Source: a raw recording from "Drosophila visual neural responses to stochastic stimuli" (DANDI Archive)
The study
The authors image neurons of the motion-detection circuit in the optic lobe of living fruit flies by two-photon microscopy during visual stimulation. They alter ion channel expression in single cell types to ask how the timing of excitatory and inhibitory inputs sets the speed tuning of direction-selective T4 and T5 cells.

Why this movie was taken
It is one of many recordings collected to measure responses of individual cell types in control and manipulated flies; this excerpt was not chosen for what it shows. The female fly is, going by its label (Tm3_GC6f_Mi1), a genetic control: Mi1 driver, no manipulation. Tm3 neurons, excitatory medulla inputs to T4, express GCaMP6f (brighter when calcium rises; excitation 930 nm). One fluorescence panel. The clip covers 0-59.69 s in 195 frames, each averaging 4 raw frames (about 0.31 s), so faster changes are blurred. Times assume 13 Hz; a series header says 3 Hz, taken as an error. Stimulus content and timing are not stored; stripes or uniform flicker are probably stray stimulus light. Frames appear already motion-corrected, so black margins or jumps may occur. 1 px smoothing, fixed contrast, no bleaching correction; scale and orientation not recorded.

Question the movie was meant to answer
Does Tm3 calcium fluorescence change over time in this control fly during the visual stimulus session, and if so where and when?

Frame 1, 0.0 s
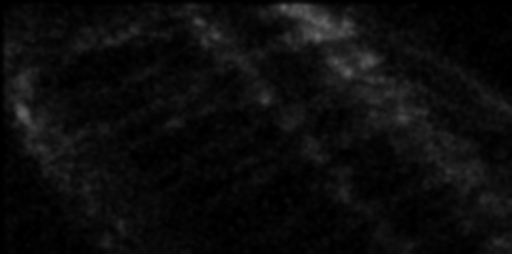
Tm3 neurons are columnar cells of the fly's optic lobe. From other work, each has its cell body outside the medulla, collects brightness-increment signals, largely from the lamina neuron L1, in the outer medulla, and sends an axon inward through the medulla to the lobula. Its branches near medulla layer 10 supply fast, cholinergic excitation to T4 dendrites, where the timing of Tm3 and Mi1 excitation relative to inhibition helps set direction and speed tuning. Neighbouring columns sample neighbouring points in space, so a moving edge should recruit them in sequence.

Here GCaMP6f reports Tm3 calcium in a fly whose Mi1 cells are, by its label, unmanipulated. The neurites form roughly parallel layers: a broad, brighter band, a thinner, beaded one beside it, and another at the opposite edge, with faint strands crossing between the last two, probably axons running along columns. These are likely layered arbors, but without orientation or scale I cannot name the layers.

Calcium signal is low across most of the arbor, with brighter patches at one end of the broad band and a small spot in the opposite edge band. One frame cannot separate activity from denser arbors or stronger expression, so this serves as the reference, not necessarily an unstimulated baseline.

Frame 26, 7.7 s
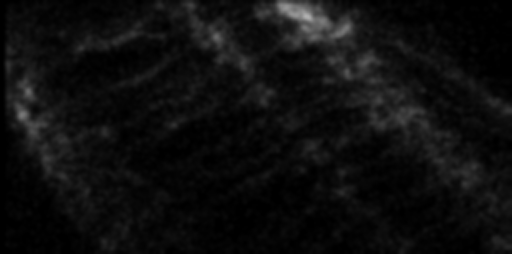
The Tm3 population passes through a trough in calcium and then two brief, separate activations. By 1.2 s GCaMP6f signal has fallen in all three arbor bands at once, and it stays low until about 3.7 s. It then nearly doubles by 4.3–4.6 s in all three bands and the crossing axons, drops back close to the trough by 5.8 s, and rises again between 6.8 and 7.4 s, easing slightly by 7.7 s. Each rise is nearly simultaneous across columns. If neural, this fits a shared drive, such as a field-wide luminance change relayed through L1, better than a slowly moving edge.

The second activation is more local. It is as strong as the first in the end patch of the broad band and the nearby beaded arbor, which finish brighter than at the start, but weaker along the rest of the broad band, where the neighbouring cluster only returns to about its initial level. Columns may therefore differ in how strongly they are driven. A depth shift could contribute, because the crossing axons sharpen and the opposite edge band changes its pattern of spots from 3.7 s, before the main rise. The same patches stand out even in the trough, so dense arbor or strong expression also contributes to their brightness.

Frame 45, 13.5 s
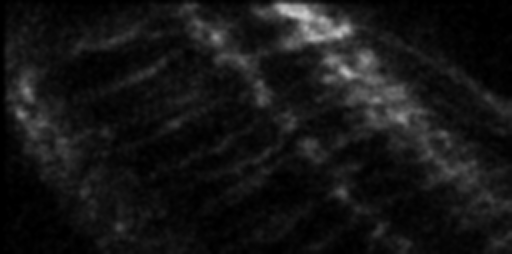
The Tm3 population probably goes through another shared drop in calcium and then a stronger activation. GCaMP6f signal falls across the broad and beaded bands over one to two seconds, a tapering loss rather than a sudden switch. It stays low through 12.6 s, with only small, scattered fluctuations, then climbs to its highest level so far by 13.5 s. This rise takes under a second, within the reporter's range, and no column clearly leads. It again fits a field-wide luminance change, with Tm3 depolarising to brightening, better than a slow edge. The onset of a repeating moving pattern could look similar, because each 0.3 s frame would blur its individual cycles; the stimulus is unknown.

The broad band gains most, now along much of its length rather than mainly at its end patch, and more of the crossing axons stand out. The gaps between neurites stay dark, which argues against added stray light. The opposite edge band rises less: its small spot stayed bright through the trough and barely gains now, so it probably marks dense arbor or strong expression. That mismatch, with the sharper axons, still leaves a focal shift possible.

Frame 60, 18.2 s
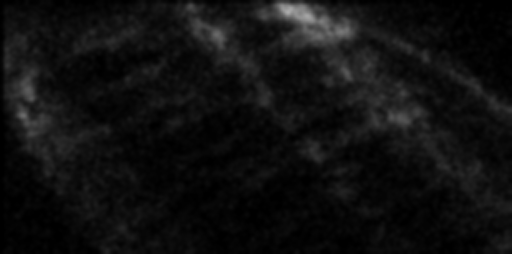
The Tm3 population probably stays activated for about 4 s, with calcium peaking twice in partly different columns before it wanes. After a one-frame dip at 14.5 s, GCaMP6f signal peaks at 15.1 s along the broad band, the beaded band and many crossing axons, then falls by 16.0 s. It rises again by 16.6 s, unevenly: the broad band's end patch, the upper beaded band and the upper edge band return to about their earlier peak or slightly exceed it, while the middle and far parts of the broad band recover only partly. Columns near the end patch thus stay active longer, so the input is not identical everywhere. A stimulus reaching those columns later or more strongly could do this, as could a change in depth.

Signal then declines to 18.2 s, apart from a small bump at 17.8 s, and the crossing axons fade and blur. A neurite running outside the broad band, perhaps a cell-body fibre, peaks at 16.6 s and loses less: it remains slightly brighter than at 13.5 s, while the middle of the broad band has fallen to about half its 13.5 s level. A calcium fall shared equally by all Tm3 compartments would not readily produce that, so a shift in depth, or slower decay in the fibre, probably contributes to the final drop.

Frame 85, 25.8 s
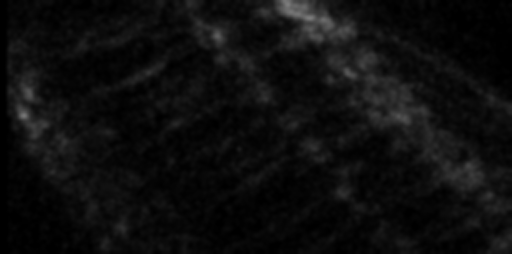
The Tm3 population shows its most convincing calcium rise so far, but it is a brief pulse. After a trough lasting from about 19.4 to 22.8 s, GCaMP6f signal climbs from 23.1 s and peaks at 23.7 s, about twice the trough along the length of the broad band, with gains in the beaded band and the opposite edge band. The same arbor patches, axon spots and narrow line of the edge band are recognisable just before and at the peak, while the outer fibre stays faint. Brightening of the same structures is easier to explain by calcium than by a new focal plane. No column clearly leads, so a shared input, perhaps field-wide brightening relayed through L1, remains plausible.

The drop after 18.2 s is less certain, because the outer fibre fades and the edge band sharpens at the same time. After the pulse, Tm3 calcium is not sustained: most of the gain is gone by 24.3 s, the broad band is back near trough level at 25.5 s, and a new, modest rise begins at 25.8 s. Meanwhile one crossing axon sharpens and the edge band's line gives way to separate spots, so tissue movement probably contributes to these later, smaller changes.

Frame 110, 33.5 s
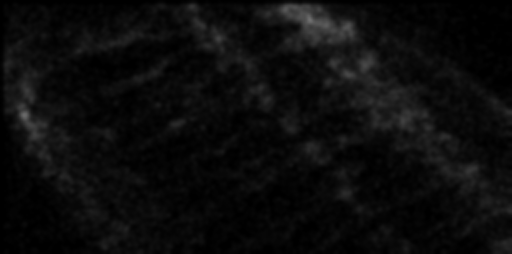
The Tm3 population probably goes through another shared calcium peak, then a trough of about 3 s and a weak recovery. By 27.1 s GCaMP6f signal has risen in the broad, beaded and edge bands and in many crossing axons. Because the axons also sharpen, better focus probably adds to this rise.

The fall is more convincingly neural. Between 28.3 and 29.5 s all three bands and the outer fibre dim together, while the edge band keeps its narrow line and the broad band's patch cluster stays recognisable. Signal remains low through 32.3 s, far longer than GCaMP6f's decay, so Tm3 input has probably stayed reduced. At 33.5 s the same patches and some axons brighten modestly, with no visible sweep across columns.

Low phases have now recurred roughly every 10 s, which could reflect a repeating field-wide luminance change relayed through L1. Without stimulus timing, that remains a guess, and repeated brain movement could contribute.

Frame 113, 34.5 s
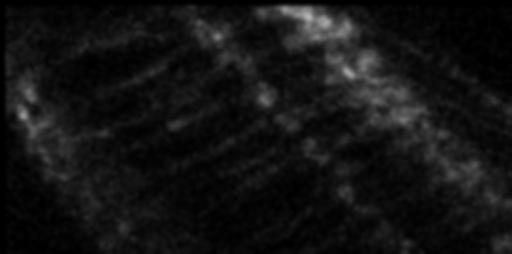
The Tm3 population probably enters another shared activation: the weak recovery noted at 33.5 s was only the foot of a larger calcium rise. GCaMP6f signal begins to climb by 33.8 s, gains strongly by 34.2 s along the broad band and in the beaded band, then rises more slowly to 34.5 s, when the middle of the broad band is about twice its 33.5 s level. The same patches, including the cluster in the broad band, brighten in place. This favours calcium entry in labelled arbors over a new focal plane, and a rise over about 0.6–0.9 s is within GCaMP6f's range. No column leads at this sampling.

Several crossing axons and the outer fibre gain too, but the uppermost axon loses signal, so a small depth shift probably adds to the change. The edge band again rises less.

Strong rises near 13.5, 23 and now 34 s are spaced about 10 s apart. That strengthens the guess of a repeating luminance drive through L1, though stimulus timing is unknown.

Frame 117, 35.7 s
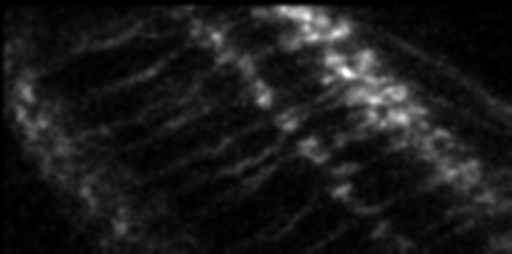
The Tm3 population climbs slowly for about half a second, then GCaMP6f signal jumps to its highest level so far, probably as a second step of calcium entry. From 34.5 to 35.1 s the arbors keep gaining, and after a one-frame dip and slight blur at 35.4 s, the broad band, the beaded band, many crossing axons and the outer fibre brighten together at 35.7 s.

The step is not the same everywhere. The far part of the broad band had already reached about its 35.7 s level by 35.1 s, whereas the middle of the band gains almost half again from 35.1 to 35.7 s and the end patch about a third. Different columns therefore receive most of their drive at slightly different times, although one such step does not establish a sweep.

Depth and motion explain only part of this. Individual neurites are crisper than at 35.4 s, paired axons between the two bands resolve, and the edge band's bright spot is dimmer than at 35.1 s while spots farther along emerge. But focus in the broad band is about as sharp as at 35.1 s and its signal is clearly higher, with the same patch cluster brightening in place. Sustained Tm3 drive followed by a further depolarisation fits best.

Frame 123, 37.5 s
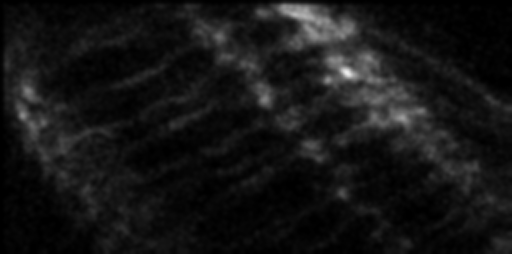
The Tm3 population probably passes the top of this activation and then loses calcium gradually. GCaMP6f signal is highest at about 36.0 s in the broad and beaded bands, stays near that level at 36.3 s, then declines through 37.5 s. The high level lasts several frames, which supports a real second step of activation at 35.7 s.

The same broad-band patches dim in place, as expected if shared excitation wanes. The far part of the band loses the largest share and the end patch the least, so columns again differ in how long they are driven. The decline takes over a second, so Tm3 drive probably tapers while the reporter decays.

Tissue movement probably contributes, mostly toward the end. The edge band's upper spots stay fairly bright while its far spots fade, a curved neurite emerges beside it, and the paired axons between the other bands blur by 37.5 s. One compact broad-band spot seems to resist dimming, which could mark dense or strongly labelled arbor, although display saturation at its peak hides part of its loss.

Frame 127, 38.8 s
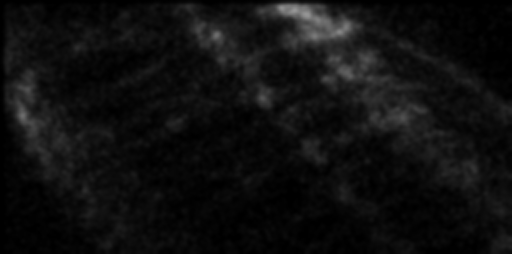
The Tm3 population probably leaves its elevated state here, as excitation is withdrawn. After a small dip at 37.8 s and a brief rebound at 38.2 s, GCaMP6f signal drops over two frames, 38.5 and 38.8 s, in the broad and beaded bands and nearly all crossing axons. The same broad-band cluster stays recognisable as it dims, which favours falling calcium. The rebound is weaker evidence for activity, because axons and the outer fibre sharpen with it, as better focus would produce.

Loss is uneven: the broad band's end patch keeps much of its signal while the middle of the band roughly halves from 37.5 s. The end patch also outlasted the rest near 16.6 s, so its columns may be driven longer. The edge band dims less while its spots blur, so tissue movement probably adds to the fall. The compact spot that had resisted dimming now fades strongly, so its brightness must depend substantially on calcium or focal depth.

Falls near 8.6, 18, 28–29 and now 38.5 s strengthen the guess of a drive repeating about every 10 s, perhaps luminance relayed through L1.

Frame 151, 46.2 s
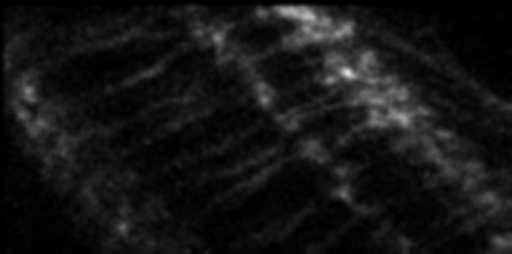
The Tm3 population probably completes another shared calcium trough and then reactivates in steps. GCaMP6f signal falls further by 40.0 s in the broad and beaded bands and stays low through 42.8 s, too long for reporter decay alone, so excitatory drive has probably stayed reduced. A small pulse at 43.7–44.0 s raises all the arbors, dips back at 44.3 s, and returns at 44.9 s. Signal then rises strongly by 46.2 s along the broad band and in the beaded band and many crossing axons. The compact spot in the broad band brightens in place, which favours calcium, and no column visibly leads.

Tissue position may change too: the edge band is a narrow line in the trough but shows separate spots from 43.7 s. Earlier low phases also showed that line. Its brightest point varies far less than its neighbours, so the line may partly be a steadily bright structure that stands out once active arbors dim, as well as a sign of movement.

The first pulse comes about 10 s after the rise near 34 s, so the onset keeps the earlier spacing even though most of the gain is delayed. A repeating stimulus, perhaps luminance relayed through L1, remains a guess.

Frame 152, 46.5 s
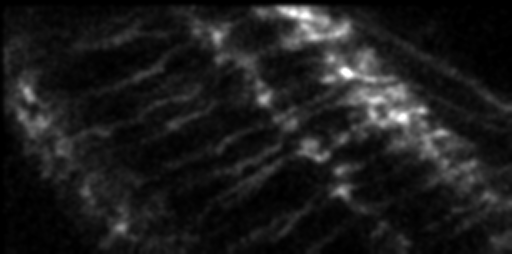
The Tm3 population makes a further abrupt gain in calcium. Within 0.3 s GCaMP6f signal rises by about a third to a half in most of the arbor: along the broad band, including most of its far part, in the beaded and edge bands, and in the crossing axons, with a smaller gain in the outer fibre. No column leads. The broad band's hazy cluster stands out as compact swellings linked by thin neurites, probably varicosities where calcium entry could drive transmitter release.

A stiller brain or small depth change probably adds a little, because several neurites look crisper. But removing lateral blur only concentrates light and would not add so much total signal to every band at once, and fine detail in the broad band sharpens only slightly. The spaces between neurites stay dark, which argues against stray light. A step of shared depolarisation is therefore the better explanation, much like the one at 35.7 s, which also came about 2 s after a rise began.

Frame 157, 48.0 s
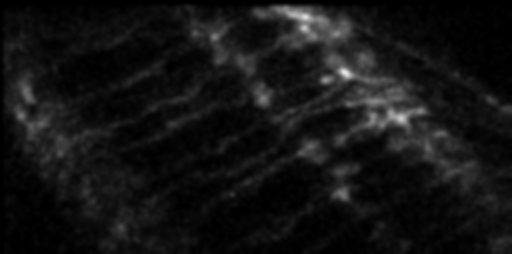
The Tm3 population probably holds its activated state for about a second, then loses calcium quickly as shared excitation drops. GCaMP6f signal in the broad band's swellings stays high through 47.4 s, then falls in two steps, at 47.7 and 48.0 s, together with the beaded band, edge band and most crossing axons; no column leads. The first step includes blur, so movement contributes there. By 48.0 s, however, fine neurites in the broad band are sharp again and the same swellings sit in place but much dimmer. Defocus alone would not dim them that way, so falling calcium is likely.

A depth shift probably adds to it: paired axons entering the broad band stand out newly, while the edge band's far spot had already begun fading before the main drop.

This fall comes about 10 s after the one near 38.5 s, so the falls keep the same spacing as the onsets. A repeating luminance drive remains a guess.

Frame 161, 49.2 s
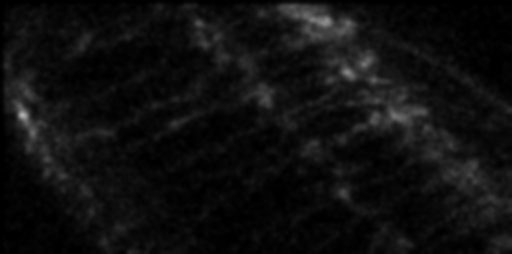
The Tm3 population probably keeps losing calcium and settles into another low phase, now more gradually than in the two-step drop before 48.0 s. GCaMP6f signal in the broad band's swellings declines in place from 48.3 to 49.2 s, nearly pausing around 48.6 s, and the beaded band and most crossing axons fade with it, with no column leading. Because the decline lasts over a second, reporter decay alone probably does not explain it; waning excitation, perhaps through L1, could.

Tissue movement clearly contributes too. In the edge band the upper spot fades while the one beside it brightens, and by 49.2 s the band has become a narrow line. The broad band's far end also holds or gains signal as its swellings dim. A shared calcium fall would not redistribute signal this way, but a depth shift would. The narrow line has now accompanied several troughs, so brain position seems to vary with the apparent rhythm, and how much of each trough is neural stays unresolved.

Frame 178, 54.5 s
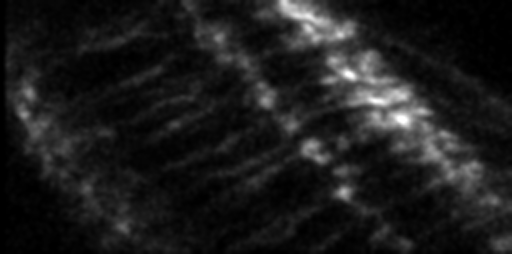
The Tm3 population probably stays in a low-calcium phase for about 4 s and then reactivates abruptly. GCaMP6f signal reaches its floor by 50.5 s and stays there through 53.2 s, apart from a brief flicker at 51.1 s that is clearest in the end patch and edge band. It begins to recover at 53.5 s, and by 54.5 s it has risen several-fold along the broad band, with strong gains in the beaded band and many crossing axons. Broad-band swellings visible at 49.2 s return in place much brighter while the gaps between neurites stay dark, which favours renewed depolarisation over stray light. No column leads.

The trough is not simple defocus, because the edge band's line and one crossing-axon spot stay compact throughout. By 54.5 s separate spots surround that line. Its brightest point has hardly changed while its neighbours have gained, so the line may partly be a steadily bright structure now joined by active arbors, and partly a depth change.

This rise follows those near 13.5, 23, 34 and 44–46 s, which supports a recurrence of roughly 10 s. A luminance or motion stimulus relayed through L1, stimulus-locked brain movement, or both could produce it.

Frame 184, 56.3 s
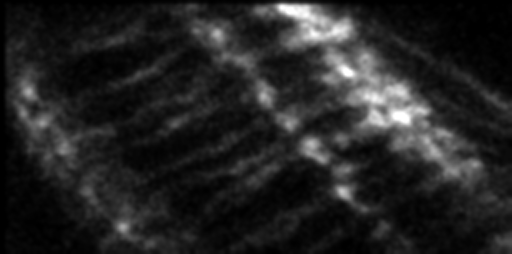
The Tm3 population reaches a first calcium peak at 54.8–55.1 s, sags, and then takes a second step up. The same broad-band swellings stay bright in place, but GCaMP6f signal falls by about 15–20% along the middle of the broad band and in the beaded band's lower part by 55.7–56.0 s, most in the far part of the broad band. The first part of this drop, at 55.4 s, comes with blur. The level stays down at 55.7–56.0 s, when the neurites are crisp again, so a modest fall in calcium, as drive adapts or eases, is a better explanation than movement. The crossing axons lose less and the upper edge band hardly changes.

At 56.3 s signal rises by about a quarter in the broad and beaded bands, with gains in the edge band and the outer fibre, and no column leads, even though neurites become softer. Loss of focus would not add signal, so this favours renewed calcium entry. A depth shift still contributes: the paired axons entering the broad band, crisp at 55.7–56.0 s, blur away, and the band's extreme far end gains little.

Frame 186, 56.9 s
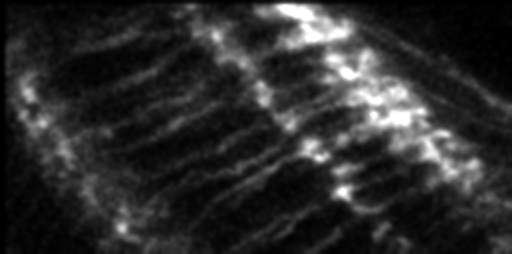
The Tm3 population probably gains still more calcium, so the rise at 56.3 s is the start of a further step in activation rather than an isolated frame. The sequence helps separate the causes. At 56.6 s, GCaMP6f signal in the broad band's swellings increases, but crossing axons and fine neurites sharpen at once and the paired axons entering the band reappear, so a stiller brain or small depth change explains part of that gain. By 56.9 s, the broad band brightens again, including toward its far end, without becoming clearly sharper. The same swellings stay in place and the gaps stay dark, which favours added calcium.

The beaded and edge bands gain in about the same proportion as the middle of the broad band, whose brightest swellings are now saturated in the display, and no column leads. The step is therefore shared by the visible Tm3 compartments. It follows the abrupt rise by about 2 s, much as at 35.7–36.0 s after the rise near 34 s. Two successive increases in shared excitation, perhaps through L1, could produce that pattern, but repeated brain movement could too.

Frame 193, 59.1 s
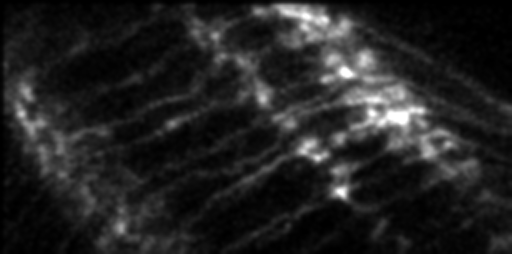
The Tm3 population reaches its highest calcium of the recording so far at about 57.2 s, peaks almost as high again near 58.2 s, and then loses calcium as excitation wanes. GCaMP6f signal falls by roughly a tenth to a seventh to 57.8 s and rebounds at 58.2 s to nearly the first peak in the broad band, and to about that peak or slightly above it in the lower beaded band and edge band. The rebound is unlikely to be mere focus, since it is shared by every band and the paired dip is modest; a second pulse of drive about a second later is plausible, though small movements could shape it.

Signal then drops steadily through 59.1 s, with the beaded band and most crossing axons dimming too and no column leading. This drop is more convincing than the wobble: at 59.1 s fine neurites and the paired axons entering the broad band are crisp, yet most swellings sit dimmer in place. Defocus would not do that. A depth shift still contributes, since the edge band's upper part narrows and keeps more of its signal while its far spots fade. The brightest broad-band swelling looks unchanged, but display saturation may hide its loss.

This fall comes about 10 s after the one near 48 s, again fitting a repeating stimulus, still a guess.

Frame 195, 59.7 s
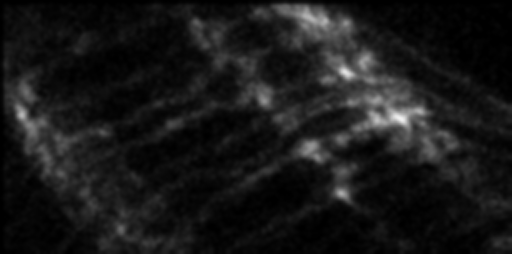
The Tm3 population probably keeps losing calcium as shared excitation is withdrawn, continuing the decline seen at 59.1 s. The first step, to 59.4 s, is the better evidence: GCaMP6f signal falls in the broad and beaded bands, most crossing axons and the outer fibre, while the main broad-band swellings keep their outlines and no column leads. By 59.7 s the brightest swelling has dropped below saturation, so it too is losing signal. In this second step, however, neurites smear and paired axons merge, so movement or defocus adds to the loss. The edge band's upper part largely holds its signal while its far spots fade, again suggesting a small depth shift.

The recording ends before a full trough. Overall, Tm3 fluorescence did change, in largely synchronous highs and lows recurring roughly every 10 s. The lows return to nearly the same floor, but the highs grow unevenly, and the last is the strongest, about 1.6 times the two before it. The middle of the broad band and the lower beaded band change most, roughly nine- to tenfold from floor to peak. A repeating stimulus acting through L1 could explain the rhythm, but its timing is not recorded, and with movement often accompanying the changes it remains a guess.

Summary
Tm3 cells are columnar neurons. In other work, they receive brightness-increment signals through L1 and excite T4 dendrites [PMC5435463]. Here GCaMP6f reports their calcium in three arbor bands and the axons crossing between two of them.

The population alternated between low and high calcium, mostly in step across columns. Signal was low near 1.2–3.7, 9–12.6, 19.4–22.8, 29–33, 40–42.8 and 50.5–53.2 s. High phases came at about 4–8, 13–18, 23.4–28, 34–38.5, 43.7–49 and 53.8 s to the end, when the last decline was unfinished. Most contained two or more peaks or steps: 4.6 and 6.8–7.4 s, 15.1 and 16.6 s, 23.7 and 27–28 s, a step at 35.7–36.0 s after the rise near 34 s, a pulse at 43.7 s followed by a step at 46.5 s, and 55 s followed by 57–58 s. The floor stayed nearly constant while the highs grew unevenly; the last was about 1.6 times the two before it and three times the first.

Plateaus and troughs lasting seconds probably reflect maintained changes in excitation, since reporter decay alone is too short. A repeating luminance or motion stimulus could drive them, but this is a guess. Brain movement or depth shifts accompanied many transitions.

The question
Partly answered. Tm3 fluorescence clearly changes over time in this control fly. From floor to peak, the middle of the broad band and the lower beaded band change most, roughly nine- to tenfold; the crossing axons change about fivefold and the upper edge band about fourfold. Calcium is best supported at 23.1–23.7, 33.8–34.2, 46.5, 54.5 and 56.3 s, when the same structures brighten in place without a matching gain in sharpness, and at 28.3–29.5, 48.0 and 59.1 s, when recognisable or crisp structures dim. Changes at 18.2, 37.5 and 59.7 s are more confounded by movement. Activity is not perfectly uniform: the broad band's end patch outlasted the rest near 16.6 and 38–39 s, and its far part rose first near 35 s, but no consistent sweep was found at 0.3 s sampling. The movie cannot show that the stimulus caused these changes, because its timing is missing, nor does it reveal direction or speed tuning. One fly gives no comparison with manipulated flies.

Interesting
1. Highs recur about every 10 s (10.0–10.5 s), often with a second step about 2–3 s later. Two other control flies of the dataset show the same interval clearly (about 9.8 and 10.2 s) and a third shows it weakly, so a stimulus schedule is more likely than movement peculiar to this fly. In other fly work, flashes of 5 s on and 5 s off are used [PMC13211874]; moving patterns shown in blocks could look the same here, because their cycles would be blurred. I am confident of the recurrence, less of the second step and unsure of the stimulus. The interval also depends on the assumed 13 Hz rate. Test by aligning traces to a stimulus log or photodiode, with grey-screen controls and L1 silencing.

2. The highs grow, unevenly, while the floor stays fixed. Stronger stimuli in later blocks or a change in the fly's state could raise Tm3 responses; so could a slow drift in depth. Confidence is high for the growth, low for its cause. Test by repeating identical stimuli in shuffled order with behaviour video and a calcium-insensitive fluorophore.

3. The edge band often looks like a narrow line in troughs. Its brightest point changes little between low and high phases while a neighbouring spot changes nearly fourfold, so part of this may be a steadily bright structure standing out when active arbors dim, and part tissue movement. Confidence is moderate that both contribute. Test with volumetric imaging and a calcium-insensitive marker.

